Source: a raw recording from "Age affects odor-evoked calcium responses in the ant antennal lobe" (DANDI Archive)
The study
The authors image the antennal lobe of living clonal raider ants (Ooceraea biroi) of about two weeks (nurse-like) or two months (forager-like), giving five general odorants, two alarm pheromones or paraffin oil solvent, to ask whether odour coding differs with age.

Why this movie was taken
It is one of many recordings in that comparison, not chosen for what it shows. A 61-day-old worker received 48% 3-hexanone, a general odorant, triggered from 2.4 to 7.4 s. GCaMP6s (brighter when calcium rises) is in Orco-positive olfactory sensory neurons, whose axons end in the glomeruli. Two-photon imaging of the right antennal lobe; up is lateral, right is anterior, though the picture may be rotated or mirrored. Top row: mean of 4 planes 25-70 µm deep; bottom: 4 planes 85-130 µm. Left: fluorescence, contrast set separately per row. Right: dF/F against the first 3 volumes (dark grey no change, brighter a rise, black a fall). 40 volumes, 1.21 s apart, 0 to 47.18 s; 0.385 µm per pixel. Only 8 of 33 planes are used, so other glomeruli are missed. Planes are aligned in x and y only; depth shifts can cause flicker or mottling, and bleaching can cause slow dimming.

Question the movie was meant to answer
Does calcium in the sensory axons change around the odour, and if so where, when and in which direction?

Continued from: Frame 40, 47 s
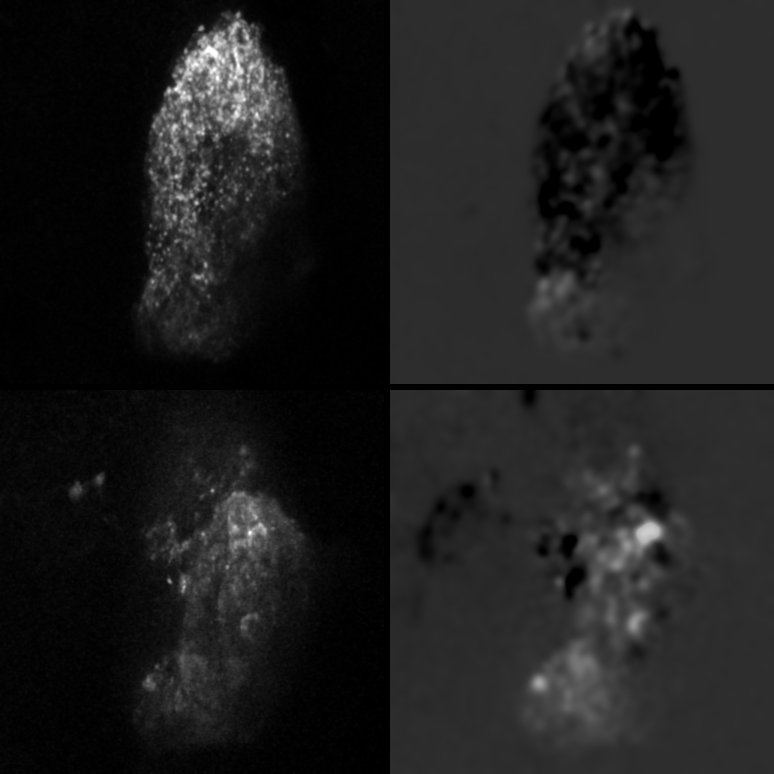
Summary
Orco-positive olfactory sensory neurons carry odour information from the antenna to glomeruli in the antennal lobe. GCaMP6s reports calcium in their axons there, the lobe's input. Before the odour, the axons were near baseline. At 5 s, calcium rose in one glomerulus-sized focus near the nominally lateral end of the deep neuropil, and weakly in a second, C-shaped spot midway along it. By 7 to 8 s neighbouring deep terminals and a superficial medial group had joined, and a late deep medial patch rose mainly between 8 and 10 s, after the trigger ended. Probably 3-hexanone drove the best-matched receptor neurons first, then less sensitive or slower ones. The first focus climbed steadily to a peak near 290% at 12 s, and input held a plateau to about 16 s. Clearance was uneven: a ring-like group beside the focus lost half its rise by about 23 s, the middle and medial terminals by about 24 to 27 s, the focus only by about 33 s. From 38 s the focus almost held, near a third of its peak, and the C-shaped spot kept its level. Lingering odorant, prolonged firing or slow calcium extrusion could sustain this. Most other superficial terminals dimmed from before the trigger, as they also do with ethanol in another ant, so bleaching and movement explain this better than inhibition.

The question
Yes, calcium in the sensory axons rises around the odour. The movie answers clearly for the main deep response and partly for the rest. The rise is first seen at 4.8 s, between 1.2 and 2.4 s after trigger onset, is broad by 8 s, and remains strong at 19 and 30 s. It lies in the deep neuropil, strongest in the first focus, and in the superficial medial terminals. A second 3-hexanone recording from this ant raises the same focus at the same time, and the C-shaped spot too, with weaker medial input; two other ants also show deep rises from about 4 to 5 s. A 3% ethanol recording from another ant shows no comparable rise, though it is not the paraffin-oil control. Decreases are unresolved, because superficial dimming began before the trigger and depth shifts recur. Nothing here addresses age.

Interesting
First, persistence belongs to particular terminals rather than simply to those recruited first. The focus and the C-shaped spot began at 5 s and lasted, but the ring-like group joined early and cleared fastest, and across the deep neuropil earlier onset does not predict longer retention. Receptor tuning or calcium handling could set this. I am fairly sure of the order, unsure of the cause; a concentration series with measured odour delivery would test it.

Second, input persisted almost 40 s after the trigger. It could mean lingering odorant, prolonged receptor firing or slow extrusion; in Drosophila, strong odour pulses can keep receptor neurons firing after the pulse (PMC4994068). In this ant's ethylpyrazine recording the same focus rises only at about 10 s, after that trigger ended, and stays raised to the end, so it is neither exclusive to 3-hexanone nor tightly locked to the trigger. I am confident the focus stays raised, but not why. Photoionisation records of the odour, antennal recordings and paraffin-oil trials would separate these.

Third, a compact spot in the late deep medial patch brightened again from about 42 to 47 s. It could be late firing in a few axons, but its swings partly follow depth movement; my confidence is low. All 33 planes with three-dimensional alignment, plus longer odour-free recordings, would tell.

